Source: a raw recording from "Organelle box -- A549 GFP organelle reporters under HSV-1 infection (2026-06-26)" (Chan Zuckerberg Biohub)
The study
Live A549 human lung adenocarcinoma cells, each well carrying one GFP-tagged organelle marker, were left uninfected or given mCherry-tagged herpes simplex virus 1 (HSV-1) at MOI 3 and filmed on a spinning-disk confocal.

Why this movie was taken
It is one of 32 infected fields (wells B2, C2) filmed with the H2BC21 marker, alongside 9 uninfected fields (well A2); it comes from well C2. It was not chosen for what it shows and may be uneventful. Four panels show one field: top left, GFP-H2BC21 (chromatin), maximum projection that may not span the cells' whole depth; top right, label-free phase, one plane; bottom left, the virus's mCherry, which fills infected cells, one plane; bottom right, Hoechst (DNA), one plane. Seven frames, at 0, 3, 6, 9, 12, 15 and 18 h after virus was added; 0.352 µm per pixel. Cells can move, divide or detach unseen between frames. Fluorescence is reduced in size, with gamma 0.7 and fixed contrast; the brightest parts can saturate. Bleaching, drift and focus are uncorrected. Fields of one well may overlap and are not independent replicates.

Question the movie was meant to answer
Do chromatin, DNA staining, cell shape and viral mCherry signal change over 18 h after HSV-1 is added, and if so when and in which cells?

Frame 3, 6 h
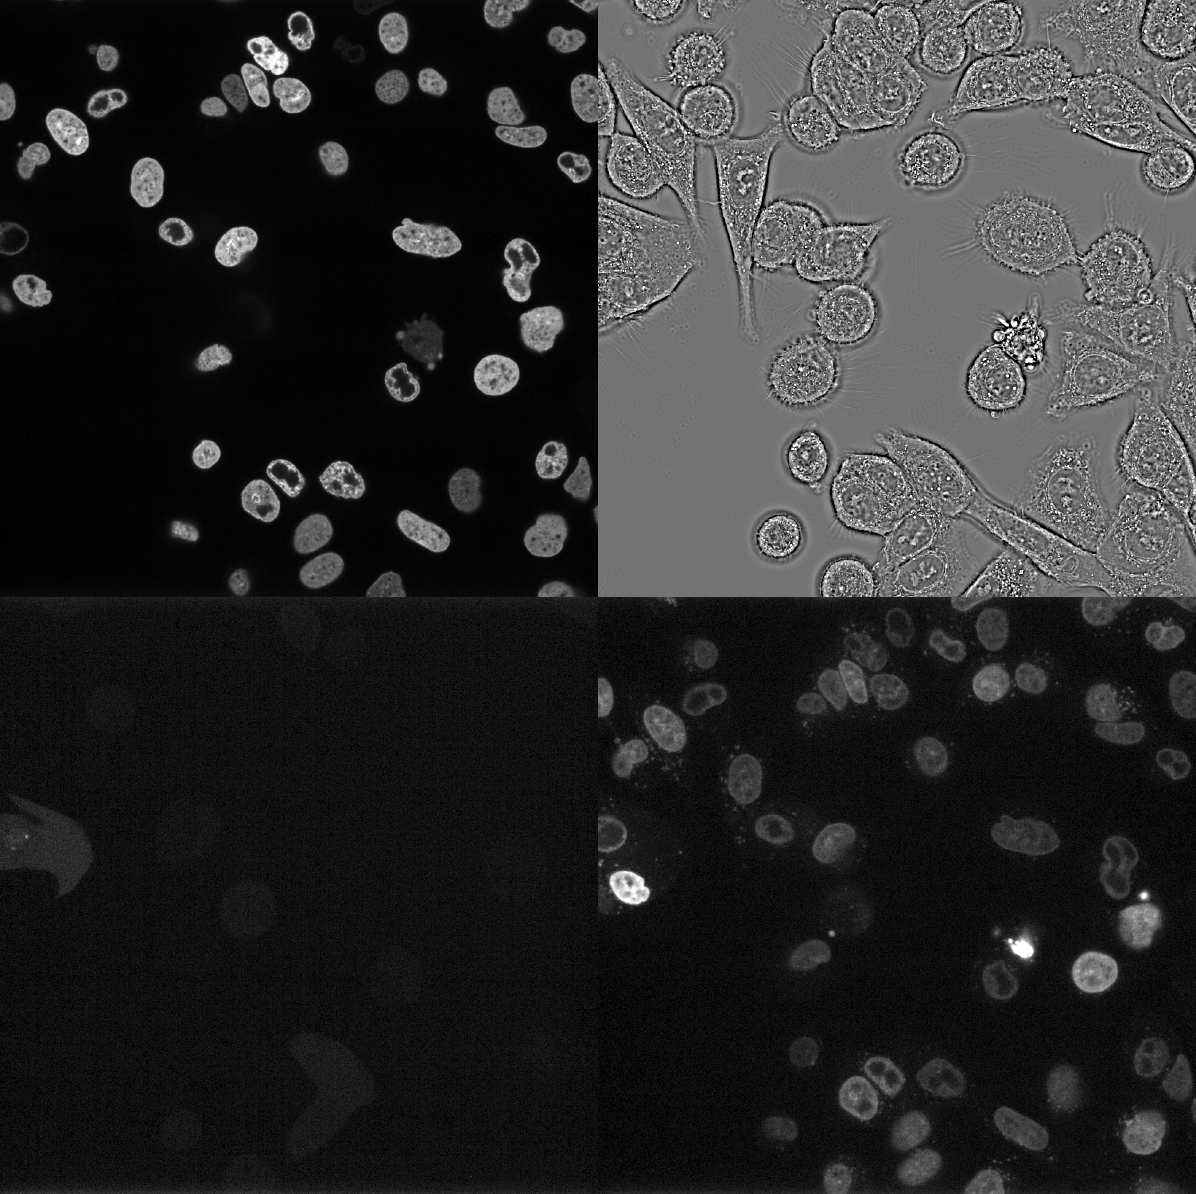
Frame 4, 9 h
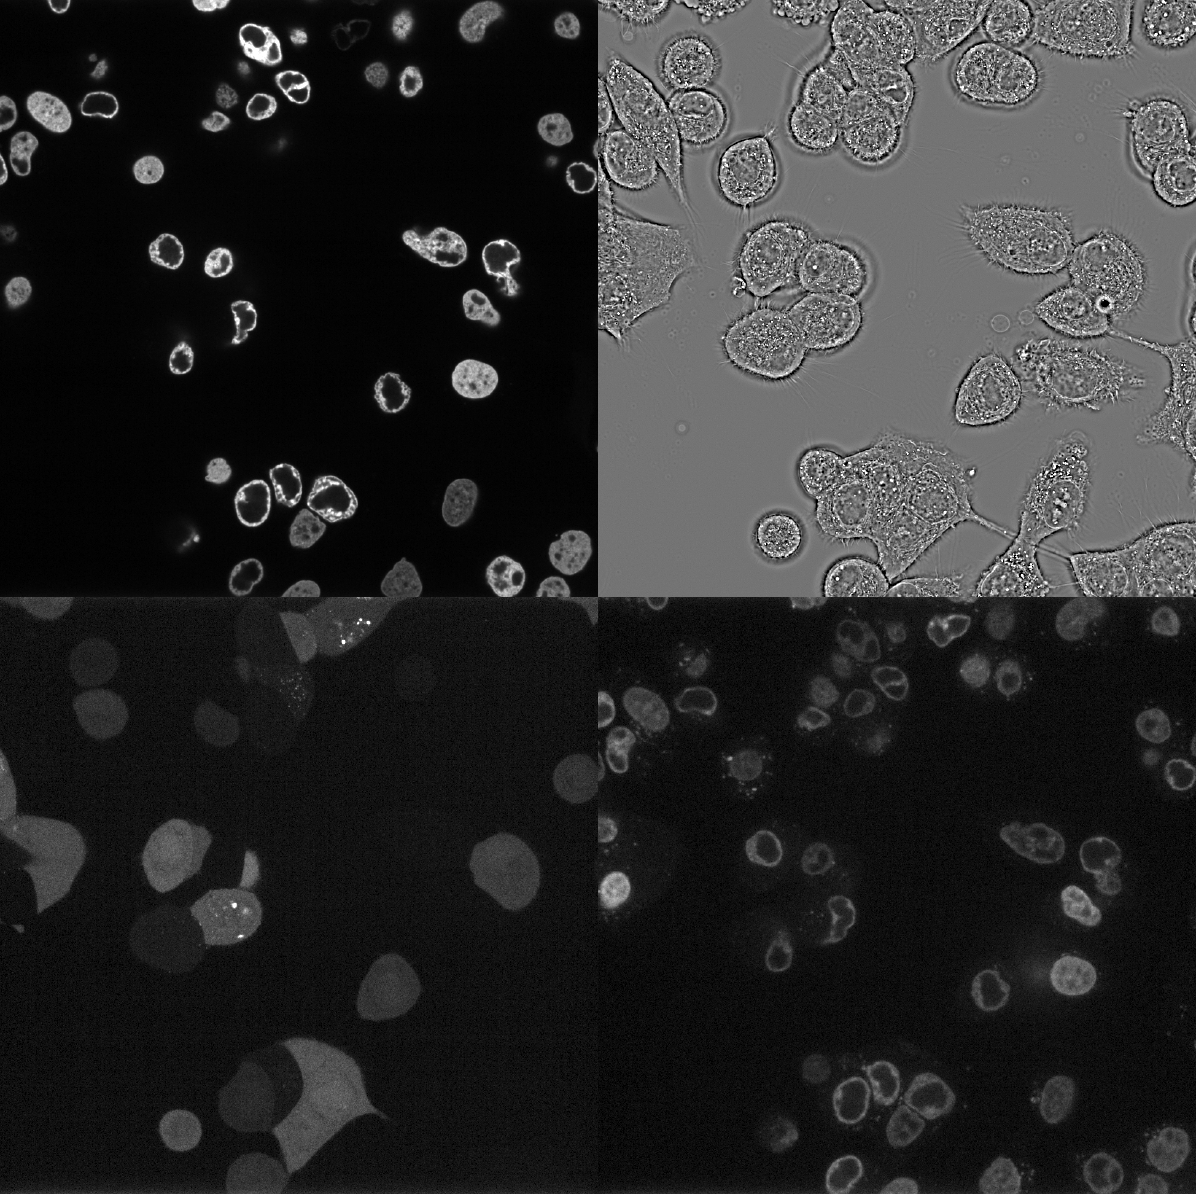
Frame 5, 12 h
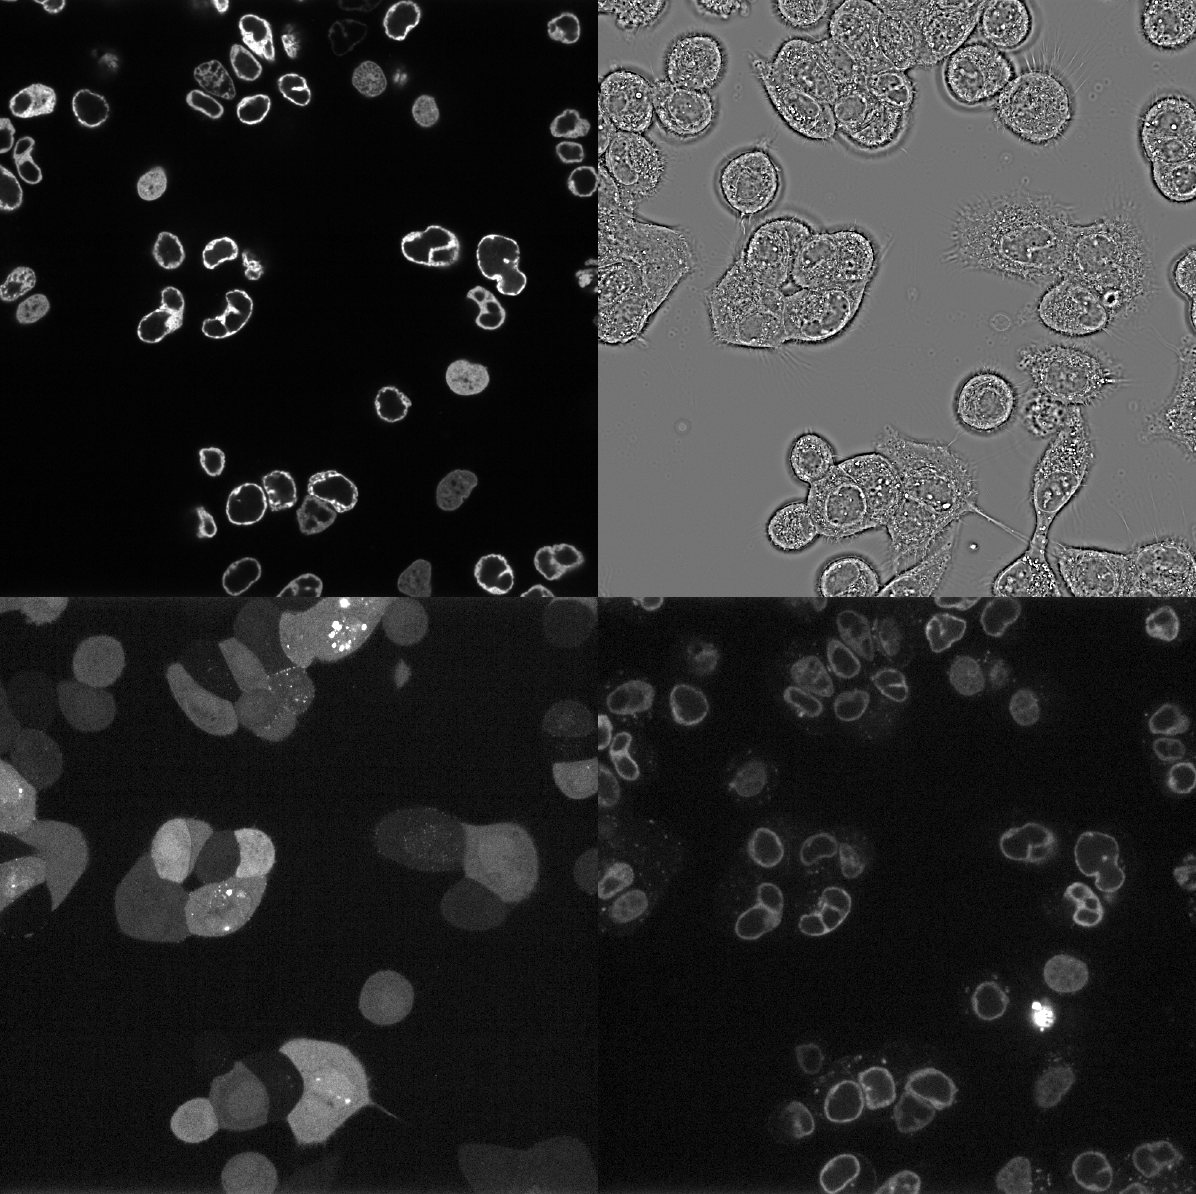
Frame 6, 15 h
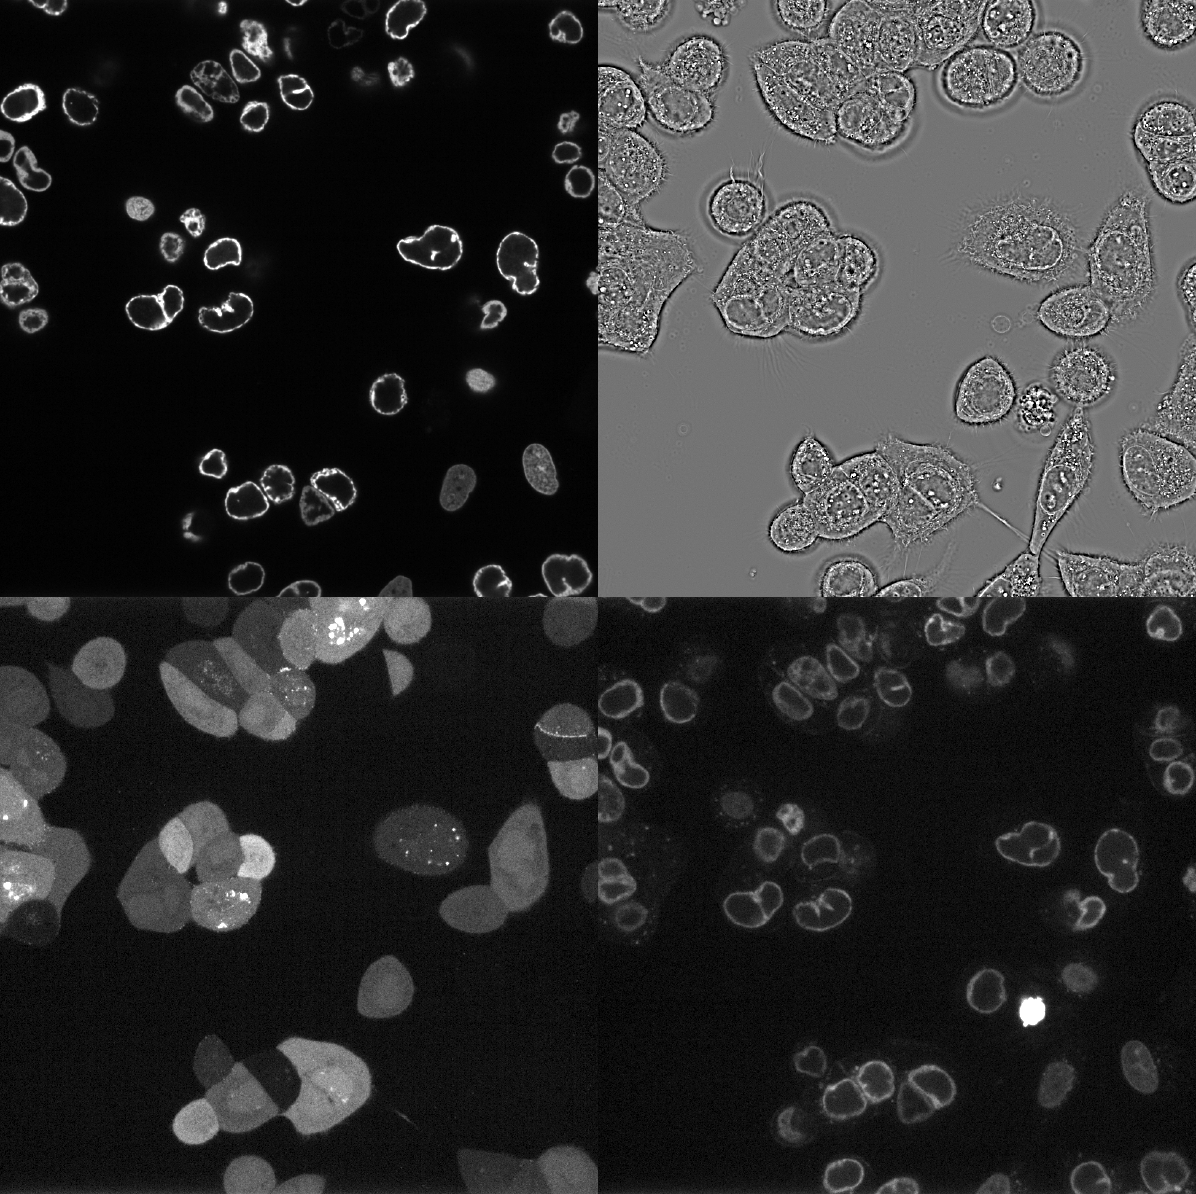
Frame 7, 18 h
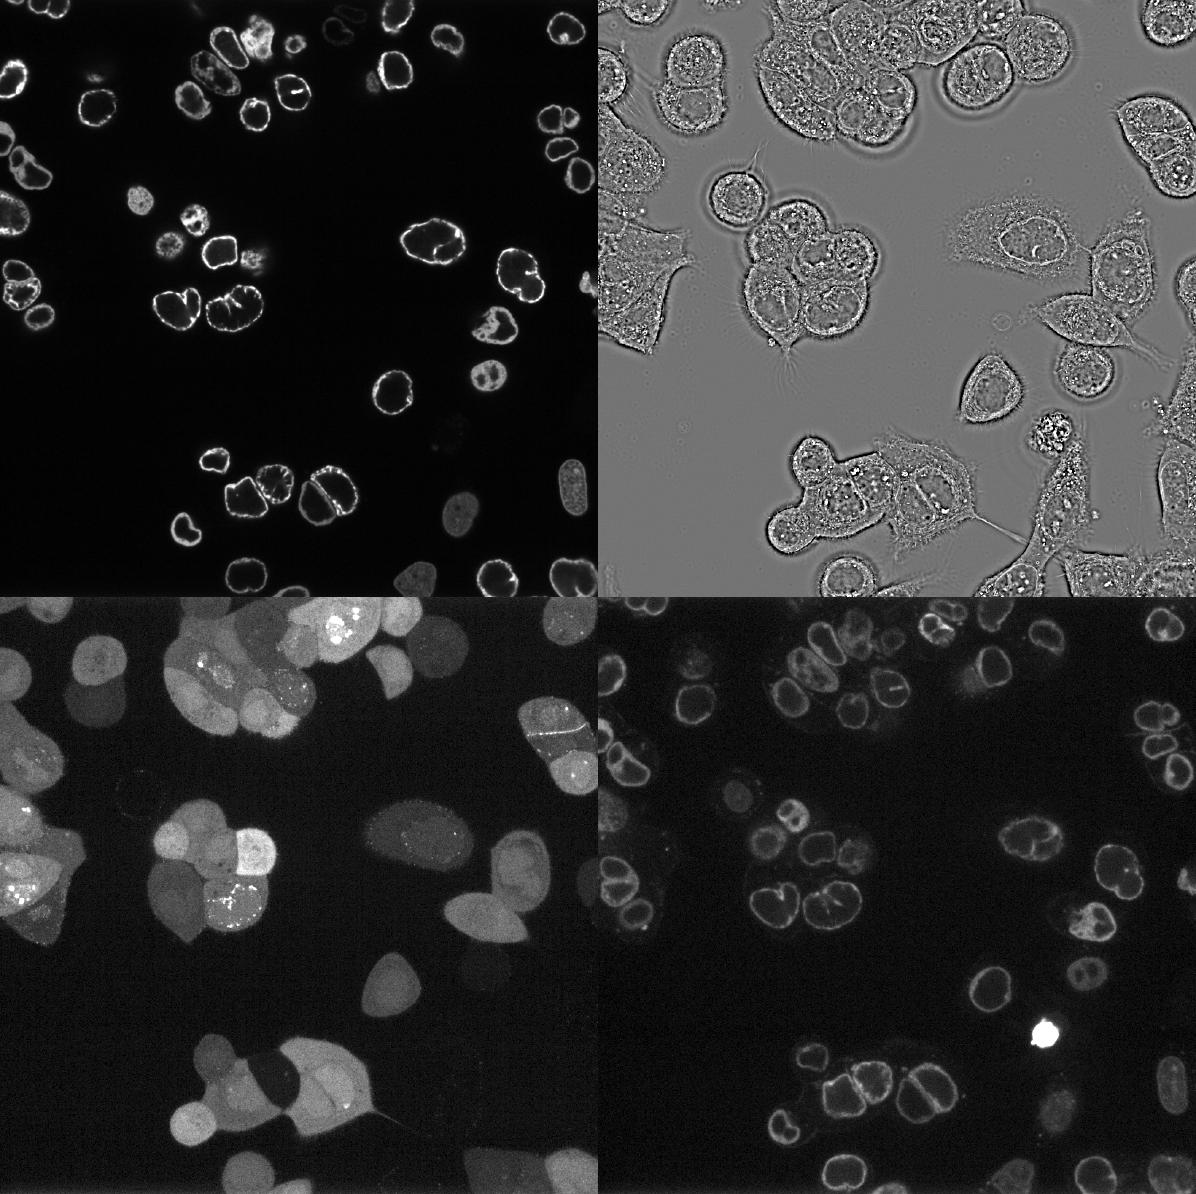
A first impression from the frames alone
Host chromatin clears fully in a cell whose viral reporter then stays dim for about 12 h. Seen: at 6 h both nuclei of this adjacent pair are hollowed in H2B and Hoechst with no detectable mCherry. One cell becomes dim by 9 h and hardly changes to 18 h, while a neighbour with similar clearing brightens several-fold. Elsewhere, a partly cleared nucleus also precedes strong reporter. Established: HSV-1 reporter output varies between cells and depends partly on how many genomes become active. Inference: compartment growth and reporter accumulation can separate, through few active genomes, a reporter-defective genome, host shutoff or a block in late expression. Clearing may therefore be the earlier and more sensitive sign of infection than mCherry.

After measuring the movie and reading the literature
Nucleus emptied by herpesvirus, yet reporter stays faint
In one herpes-infected lung cell the host chromatin was pushed to the nuclear edge by 6 h after virus was added, but the red viral reporter rose only slightly by 9-12 h and then stopped at about a tenth of its neighbours' level; it was the dimmest of 42 such nuclei that could be followed.

As herpes simplex virus replicates it fills the nucleus with viral compartments and pushes host chromatin to the rim. The first reader reported a cell in which this happened early while the virus's mCherry stayed faint. What would decide the cause (genome number, reporter sequence, late protein, an mCherry z-stack) cannot be tested here.

The observation holds for one cell. The upper nucleus of the pair is hollow in H2B and Hoechst at 6 h with no clear mCherry, and stays hollow to 18 h. Its mCherry is 42 at 9 h and 48-51 at 12-18 h, over a background of 21-23, while its sister reaches 327 and the cells to the right more than 400. At 6 h the sister is only partly cleared, contrary to the first description. Glow from neighbours is too weak to matter. The single-plane Hoechst rim is as bright as the sister's, so poor focus is unlikely though not excluded. The H2B maximum projection would tend to hide hollowing, not create it.

Of 42 tracked nuclei hollow at 9 h in four infected fields this is the dimmest (50; median 362) and the only one at or below 60. Two cells in well B2 show a milder version, at about 81 and 105. Three other hollow nuclei were dimmer at 18 h; two had only just cleared, and the third, at a field edge, is uncertain. Uninfected fields gave no true ring in 624 measurements.

Does clearing bring an early stop? Cells hollow at 6 h gained less between 12 and 18 h than those first hollow at 12 h (55 against 178; 11 and 12 cells; p=0.002). Aligned to clearing, the difference is not significant (p=0.07, or 0.12 without this cell), and final levels do not differ. This suggests that accumulation slows with time after clearing and does not mark early cells as special.

The claim that clearing is the earlier, more sensitive sign is not supported as a rule. At 6 h seven nuclei were hollow without mCherry and six had mCherry without clearing, and the balance reverses with the cut-off. All seven carried mCherry by 9 h. Slow fluorophore maturation (established knowledge) could explain the gap.

The likeliest reading is the low end of known variation. The nearest study found that dim cells mostly stay dim and carry fewer replicating genomes (PMC5161387), and chromatin displacement is well described (PMC6832731). A reporter-defective genome or shutoff would also fit. The record has no paper. What is left as new is one cleared-but-dim cell followed live.

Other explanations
1. Reporter-defective genome mixed with a few intact ones (about 13%). For: full clearing with about a tenth of the signal; 3.3 SD outlier. Against: intermediate cells suggest a continuum. Untested.
2. Early shutoff or a failing cell stopping reporter synthesis (about 13%). For: plateau by 12 h; radial, spoke-like H2B at 15-18 h. Against: cell stays attached, nucleus keeps its size, sister unaffected. May overlap with the main explanation. Untested.
3. Block before late expression with compartments intact (about 5%). The record does not give the reporter's promoter. Untested.
4. Out-of-plane cell, neighbour glow or misassigned nucleus (about 4%). Against: checks. Not fully excluded without an mCherry z-stack.
5. Clearing not caused by virus. Against: 0 true rings in 624 uninfected measurements versus 116 hollow of 148 nuclei at 18 h in infected fields.

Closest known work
NEAREST: PMC5161387 (opened; passages): HSV-1 with mCherry from a CMV promoter; single-cell fluorescence varies widely, largely keeps its rank to 16-18 h and correlates with the number of replicating incoming genomes and with late-gene expression. Same: persistently dim infected cells. Differs: Vero, HeLa, HFF; MOI 10-100; no chromatin clearing per cell in the passages read. Left as new: one cleared-but-dim cell followed live with H2B, DNA stain and reporter together.
PMC6832731 (opened; passages): live H2B-ECFP B cells and Hoechst-stained Vero cells with EYFP-ICP4 virus; compartment growth and chromatin displacement are concurrent. Differs: reporter is a compartment protein; no dim cleared cells in passages read.
PMC7948757 (opened; passages): two-colour timestamp virus; infection stages vary widely; late gC-mCherry appears only in stage 3.
PMC6570482 (opened; passages): extreme variability; abortive cells stop before replication compartments, unlike this cell.
PMC5671993 (opened; passages): mCherry onset differs by more than 3 h and is not always indicative of level.
PMC12153267 (opened; passages): late Venus-Us11 is heterogeneous; progeny above a threshold.
PMC10374626 (opened; passages): multiplexed heterogeneity, including A549.
PMC13757682 (opened; passages): review of chromatin marginalization.

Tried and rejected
- Glow, saturation, bleaching and track swap as causes of the dim cell: not supported. Focus: unlikely, not excluded.
- Early clearing predicts lower final mCherry: not significant (p=0.10-0.69 at three thresholds).
- Early-clearing cells make less reporter once aligned to clearing: not significant (p=0.07; 0.12 without the dim cell). The late-gain difference therefore mostly reflects time since clearing.
- Clearing always precedes mCherry: rejected; 6 nuclei at 6 h and 14 at 9 h have mCherry above 30 without clearing, and the balance depends on cut-offs. All 7 nuclei hollow without mCherry at 6 h carried mCherry by 9 h (42-232), so an interval shorter than the 3 h spacing explains them. Four of the 7 are in the main field.
- In the main field the lower-right nucleus carries mCherry before clearing, but it shares its level with the right-hand nucleus without a visible border, so both may lie in one cytoplasm.
- Automatic track of B2_2 (550,506), ending at 22, is a nucleus swap by eye and not a dim cell; it remains among the automatic links listed in a check.
- Other low hollow nuclei at 18 h in C2_4 and B2_4 (one) cleared only at 15-18 h.
- Correction to my first draft: the three hollow nuclei dimmer at 18 h exclude this cell.
- The hollow test merges touching nuclei and drops borders; tracking loses many cells and is not checked by eye for every track.

